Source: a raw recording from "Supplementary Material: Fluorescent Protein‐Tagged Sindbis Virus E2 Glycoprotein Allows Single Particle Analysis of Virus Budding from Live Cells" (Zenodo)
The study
The authors infect BHK-15 (baby hamster kidney) cells with Sindbis virus whose E2 envelope glycoprotein is fused to mCherry, and film live cells by confocal microscopy to follow the glycoprotein and virus particles. Other videos show other times after infection, or mutant viruses.

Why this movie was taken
The parent recording was made to compare mCherry-E2 with a Golgi stain; this enlargement shows the gap between two cells, where the authors describe filopodial extensions. Red is mCherry-E2, in cell membranes and in virus particles alike. Green is BODIPY FL C5 ceramide, a lipid dye used as a Golgi stain that also labels other membranes. Yellow is overlap; bright areas are saturated, so yellow alone does not identify Golgi. Cells were stained 1 h before imaging at 6 h after infection (the paper's figure legend says 4 h). No stimulus during recording is reported. 39 frames, about 7.77 s apart, 0 to 295.3 s; fast movements between frames may be missed. About 0.090 µm per pixel; native pixel size unknown. Rendered 8-bit video, with the time stamp and scale bar cropped off.

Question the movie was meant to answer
Where is the red and green signal in and between the two cells, and does its position change over about 5 min?

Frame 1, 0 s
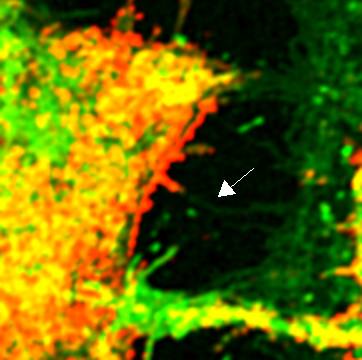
Sindbis virus turns the host cell's secretory pathway toward making its envelope. From other work, the precursor of E2 is made in the ER with E1, matures through the Golgi and late secretory pathway and reaches the plasma membrane, where E2 gathers in patches and particles bud (PMC5850396). mCherry-E2 therefore marks glycoprotein in transit, at the surface and in virions. BODIPY ceramide collects in the Golgi, but its fluorescent lipid products also spread to other membranes. The film asks whether these two signals shift in and between neighbouring cells over five minutes.

At this stage, one BHK cell is already heavily loaded with mCherry-E2, mixed with ceramide label through most of its body; saturation prevents picking out the Golgi. Its free edge is a rim dominated by mCherry-E2, consistent with glycoprotein delivered to the surface, and it extends short E2-bearing protrusions, one about 2.5 µm long, into the gap. Across the gap, thin ceramide-labelled membrane carries little E2, though E2 is strong farther back. It sends out faint strands, and one already crosses the gap almost to the tip of that E2 protrusion, so the two cells may be in touch there from the start. A thick process containing both labels spans the gap, and a slender, mainly ceramide-labelled projection rises from its base. Whether this process joins the two cytoplasms cannot be told. The isolated spots in the gap are mostly ceramide-labelled, probably vesicles or pieces of membrane; one still frame cannot identify virions.

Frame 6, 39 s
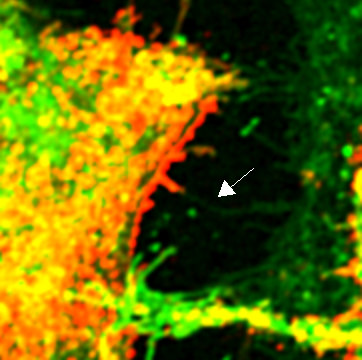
Over these 39 s, the E2-rich edge holds steady while the membranes around it are remodelled. The short E2-bearing protrusions in the gap keep nearly the same length and position, so they are not quickly extending and retracting; an actin core probably supports them, though actin is not labelled. The neighbour's faint ceramide strand runs right up to the tip of the longest one, with no E2 detected along it.

The thick spanning process is livelier. From about 8 to 23 s, ceramide-rich membrane arches from its upper margin. By 31 to 39 s, the arch has given way to short, separate projections, and the base looks more like a meshwork of strands. This fits ruffling or filopodial activity, although movement through the focal plane could contribute. Along its opposite margin, small E2-bearing bodies and a beaded strand change place from frame to frame, so some E2 is mobile here, but too fast to track.

In the thin cell margin opposite, a bright ceramide-labelled body breaks up or moves away, and similar spots appear nearby between frames. These are probably vesicles transported along the cytoskeleton, but the sampling is too sparse to follow each one. The rod-shaped ceramide structure in the gap pivots, suggesting it is flexible or loosely tethered. No transfer of E2 between the cells is evident.

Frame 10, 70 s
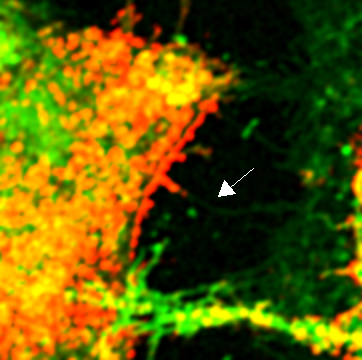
The membrane around the spanning process keeps remodelling while the E2-rich edge stays put. Its slender ceramide-labelled projection is straight until about 54 s, then by 62 to 70 s it kinks, swings toward the E2-loaded cell and gains a bright bead near its tip, either membrane bunching up or overlap with a nearby spot. An arched strand rises again from the process's upper margin by 54 s and persists, while gaps open in the meshwork at the base. This supports repeated filopodial remodelling, probably actin-driven.

The longest E2 protrusion makes a first small move. At 54 s a faint E2-bearing tongue pushes out along the neighbour's ceramide strand, and by 70 s a small E2 bead sits about 0.3 µm beyond the old tip. Tip and strand are continuous as far as the image can resolve, so the two membranes are probably in contact already; fusion cannot be judged and E2 transfer is not shown.

Inside the E2-loaded cell, many E2-bearing bodies jostle and change shape without travelling far, suggesting crowding or tethering. Ceramide label weakens there relative to E2, and in the opposite cell too; photobleaching or focal drift could explain this, so it is not evidence of lipid export.

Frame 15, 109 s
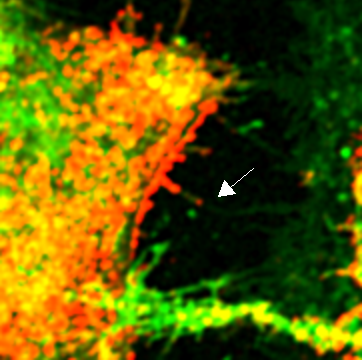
The longest E2-bearing protrusion now reaches farther into the gap, the first sustained outward E2 movement here. Its tip nearly holds until about 85 s, then a small E2-bearing body advances roughly 1.4 µm by 109 s, drawing out a faint E2- and ceramide-labelled stalk while the thick base stays put. That averages about 0.06 µm/s, plausible for actin-driven growth of a filopodium with E2 at its tip. The tip moves along the neighbour's faint strand, which already reached it, so the strand offers an alternative: a vesicle, virion or patch of membrane may be drawn along it. In other cells, actin flows back along protrusions toward the cell body at 1–5 µm/min and carries bound viruses with it (PMC2518865); the tip's 3.7 µm/min toward the neighbour falls in that range, so speed alone does not decide. Delivery to the neighbour is not shown.

The pivoting ceramide rod now lies nearly flat, near faint E2 spots that suggest a thin tether. On the spanning process, the slender projection opens into a loop and the basal meshwork fills in, so filopodial remodelling continues.

Ceramide label inside the loaded cell dips and recovers, making focal drift likelier than bleaching alone.

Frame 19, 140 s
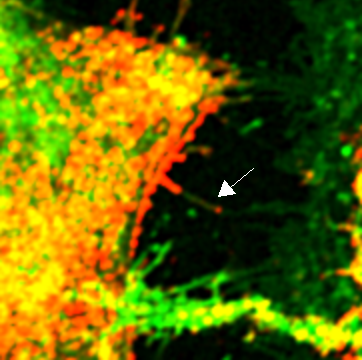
The E2-loaded cell keeps extending its long, thin protrusion toward its neighbour. The E2-bearing tip advances a further 1.9 µm or so in 31 s, moving outward at every time point at the earlier 0.06 µm/s, with no pause or reversal. The thick E2-rich base stays fixed while a thin stalk carrying faint E2 and ceramide lengthens unbroken behind the tip. The stalk carries more ceramide than the faint strand ahead of the tip, so membrane is being added as the tip passes rather than a bare particle crossing. This favours a membrane-covered filopodium over a free virion, but not one cause of the motion: actin assembly at its tip may push it out, or the neighbour's strand, along which it travels, may be pulling it. E2 has not visibly entered the strand ahead or the neighbour's margin.

The spanning process has slowed its remodelling: its loop opens at the end into two prongs, and its arched strand persists. A small E2 spot beside the prongs barely moves, so outward E2 movement is local rather than a general drift.

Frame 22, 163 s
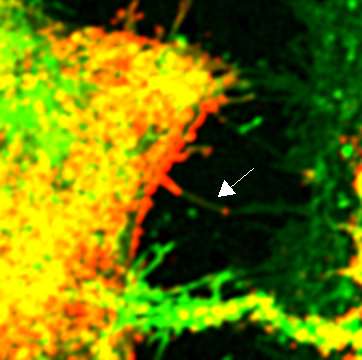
The long protrusion slows and then stalls. The E2-bearing tip gains about 0.4 µm by 148 s and 0.3 µm by 155 s, then shows no further advance by 163 s. It slows as it rounds the bend in the neighbour's strand, so the distal stalk now curves to follow the strand, which continues ahead of the tip as before. Its thick base stays fixed and the stalk unbroken. Contact itself is not new, since the tip has followed this strand throughout its growth, so first contact cannot explain the stop. Adhesion, tension along the bent stalk or resistance from the strand may now balance the driving force; a pause in actin assembly alone could also explain it. No E2 passes beyond the tip, and fusion of the two membranes cannot be resolved.

The two-pronged projection on the spanning process changes little, while thin strands below its base become clearer. Ceramide label brightens across both cells and the gap between 155 and 163 s; such an abrupt, shared rise suggests changed focus or excitation, not lipid delivery or new Golgi entry of E2.

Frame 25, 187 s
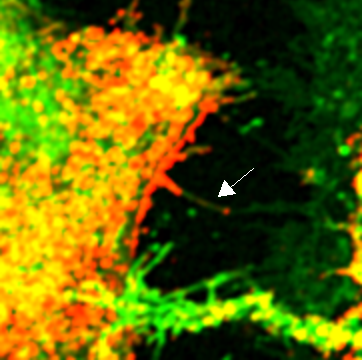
The filopodium barely grows now and holds its place on the neighbour's strand. Its E2-bearing tip creeps about 0.25 µm farther out by 179 s and slips back most of that by 187 s, while the stalk and thick base persist. This supports an adhered or mechanically balanced tip, though stalled actin assembly remains possible. No E2 passes into the strand ahead, so over these 24 s contact is not accompanied by visible transfer.

Elsewhere, the spanning process keeps its two prongs. Above its arched strand, a short curved body with ceramide and a spot of E2 appears in the gap at 171 s, is reduced to a ceramide spot by 179 s and is gone by 187 s: a passing membrane fragment or a projection crossing the focal plane. By 187 s the arched strand has thin distal branches, one running back down to the process. That suggests continued local branching, or strands coming into focus.

Inside the loaded cell, ceramide signal falls again relative to E2, so the earlier rise did not last. The dimming makes rounded E2-bearing bodies, some with dark centres, easier to see. They are probably vesicles or vacuoles with E2 in their membranes, not newly formed structures.

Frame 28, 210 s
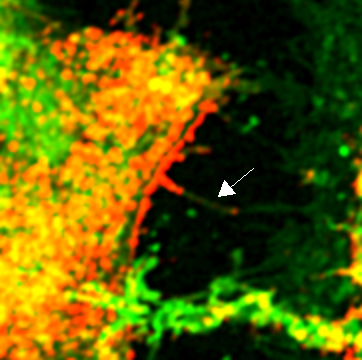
The filopodium resumes growing after its pause. Its E2-bearing tip advances at every time point, about 0.7 µm in all, at roughly half the earlier pace (0.03 µm/s), while its thick base stays fixed. The tip follows the line of the neighbour's strand, so it may be sliding along that membrane or being pulled by it; renewed actin assembly would look the same. The stalk and tip dim slightly, perhaps from stretching or focus, and no E2 is seen beyond the tip.

Meanwhile, one prong at the base of the spanning process retracts about 2 µm, fastest at first, and its end swells into a bulb. Membrane probably gathers there as the actin core shortens. The process's broad base also starts to come apart from the fan of membrane on the loaded cell, gaps opening between them, although a connection remains. Farther along, the arched strand compacts into a looped mass, and an upright ceramide-labelled projection appears above it from 202 s. Neighbouring protrusions are thus extending and retracting at the same time, which points to local control rather than whole-cell drift.

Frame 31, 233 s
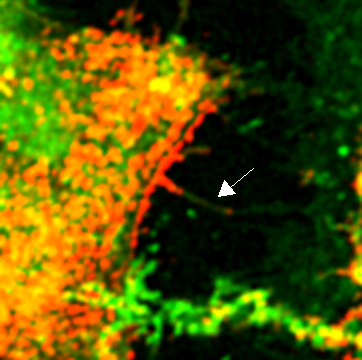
The filopodium pulls back, reversing nearly all of its latest gain. Its E2-bearing tip withdraws about 0.65 µm between 210 and 218 s, at 0.08 µm/s or faster. It then holds, and by 233 s has crept forward again by about 0.2 µm. The thick base stays fixed and the stalk unbroken, so the thin distal part shortened. Probably actin assembly at the tip briefly fell behind rearward actin flow, or a grip on the neighbour's strand slipped. The strand still lines up with the tip, but no E2 is left on it, so the retreat gives no sign of transfer, and any attachment to the strand must be able to slip or stretch.

On the spanning process, the upright ceramide-labelled projection seen at 210 s shrinks step by step and is lost by 233 s, and the thin strand along the upper margin fades. Retraction is likely, but at 233 s both ceramide and E2 dim, in both cells, so a focus shift may contribute. The fingers at the base persist with little change.

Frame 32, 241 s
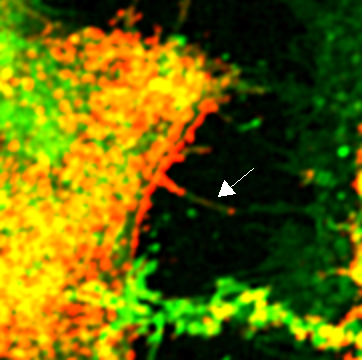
The filopodium holds its shortened length after the retreat. Its E2-bearing tip shifts outward by only about 0.2 µm, too little to call renewed growth, and the thick base and stalk are unchanged. Actin assembly and rearward flow are probably close to balance again. The neighbour's aligned strand shows more clearly but still carries no visible E2, so there is no sign of transfer.

Ceramide and E2 both brighten within one frame, in the loaded cell and more faintly in the opposite cell, undoing the dip at 233 s. A rise shared by two separate labels and two cells suggests focus or illumination, not E2 entering the Golgi. Thin strands at the loaded cell's upper corner and below the spanning process's base also become clearer, so they may not be new growth.

The upright projection on the spanning process does not return with the brighter label, nor does the thin strand along its upper margin, which makes their retraction more likely than simple dimming.

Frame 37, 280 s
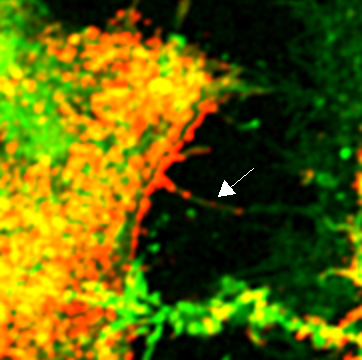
The filopodium starts growing again, and for the first time the E2-rich membrane behind its tip is redistributed. The tip slips back slightly, by about 0.3 µm, until 256 s, then advances roughly 1.0 µm by 280 s, near 0.04 µm/s. The end of the thick base, fixed until now, narrows into a bead separated from the base by a thin neck. That bead moves outward about 0.65 µm from 256 s, half of it in the last 8 s, and a fainter E2 spot appears farther along the stalk. Stretching may be pulling E2-rich membrane outward as actin assembly, or traction on the neighbour's strand, extends the tip. Transport of vesicles or virions along the stalk is possible, but the bead's identity is unresolved. The aligned strand still carries no visible E2.

At the spanning process's base, two ceramide-labelled fingers become a single pointed one between 241 and 249 s, by retraction or merging. The link between that base and the rest of the process thins to about 1.5 µm by 264 s but does not break, as if the process were being drawn out or were retracting from the loaded cell. A curved strand bearing E2 and ceramide becomes evident beneath the process, possibly a new protrusion or one coming into focus.

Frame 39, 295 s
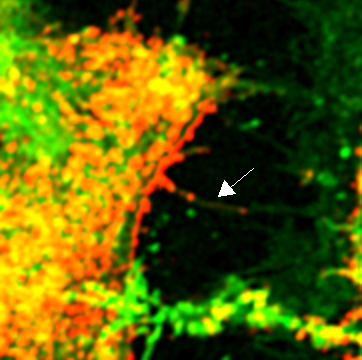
The filopodium ends the film still extended after one more short step. Its E2-bearing tip advances about 0.6 µm by 288 s, then slips back by about 0.2 µm. The E2 bead behind it moves outward about 0.4 µm in the same 8 s and then stops, with a smaller E2 spot trailing between it and the thick base, which stays fixed. Because tip and bead move and pause together, the distal stalk was probably pulled outward as a unit, by traction on the neighbour's strand or another stretching force. Independent transport of a vesicle or virion is less favoured, though not excluded. The strand beyond the tip still shows no visible E2, so five minutes of outward E2 movement and apparent contact end without detectable transfer.

At the loaded cell's upper corner, a thin protrusion with faint E2 and ceramide reaches roughly 1.3 µm farther, probably another extending filopodium. The curved strand beneath the spanning process is largely lost by 295 s, through retraction or leaving focus, so it was not a lasting new protrusion.

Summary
Sindbis-infected BHK cells deliver mCherry-E2 through the secretory pathway to the surface, where protrusions, probably actin-based filopodia, can carry it outward. The loaded cell keeps an E2-rich edge almost fixed for 295 s while one protrusion grows from about 2.5 to 8 µm. A faint ceramide-labelled strand from the neighbour already runs to its tip at the start, and the E2-bearing tip travels along that line. The tip advances at about 0.06 µm/s from 85 to 140 s, slows where the strand bends and nearly stops at 163–187 s. It advances again to 210 s, retracts about 0.65 µm by 218 s, and regrows from 256 to 288 s. During regrowth, an E2 bead separates from the thick base and moves outward, stopping when the tip does. Meanwhile, the process spanning the gap repeatedly puts out, branches and loses ceramide-rich projections; its body becomes thinner and more beaded, and after 187 s its link to the loaded cell thins to about 1.5 µm without breaking. Rounded E2-bearing bodies in the loaded cell jostle without clear net transport. Abrupt brightness changes shared by both cells, at 233–241 s in both labels, probably reflect focus or excitation.

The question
Partly answered. E2 and ceramide overlap through most of the loaded cell and in the spanning process; E2 dominates the free edge, while ceramide dominates the opposite cell's thin margin, although E2 is strong farther back (0 s). Position does change: compare 0, 109, 187 and 295 s for outward tip movement, 210 and 218 s for reversal, and 280–295 s for the bead. The E2-rich edge and a shorter neighbouring protrusion barely move. No E2 visibly passes beyond the tip, but E2 already in the opposite cell and the 7.77 s interval could hide small transfers. Saturation prevents assigning overlap to Golgi, and virions are not identifiable.

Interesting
First, the long filopodium follows a neighbour's strand that was there before it grew, pausing and slipping back, while a nearby E2-bearing protrusion stays short. The strand may guide or pull it: the tip's 3.7 µm/min matches growth but also rearward actin flow along protrusions in other cells, 1–5 µm/min (PMC2518865). In Vero cells, Sindbis virus with fluorescent E2 induces extensions, longer than 10 µm and containing actin and tubulin, that contact neighbours without joining membranes or cytoplasm (PMC5158078); whether this shorter one is related is unknown. Alignment and prior presence of the strand are clear, adhesion only probable. Distinct membrane labels for each cell, actin and tubulin labels, faster three-dimensional imaging and cutting the strand by laser would test this.

Second, the E2 bead leaves the thick base and moves with the tip. This could be stretched membrane, a vesicle or a virion. The shared motion is fairly clear, the identity unknown. A capsid label with mCherry-E2, followed by correlative electron microscopy, would distinguish them; actin inhibition would test what drives the motion.

Third, E2 dominates the stable edge, while ceramide dominates the active projections on the spanning process. The cell may sort E2 away from remodelling membrane, but saturation and dye spread make this tentative. Unsaturated imaging with a neutral membrane marker and an actin label, plus FRAP of E2 at both sites, would test it.

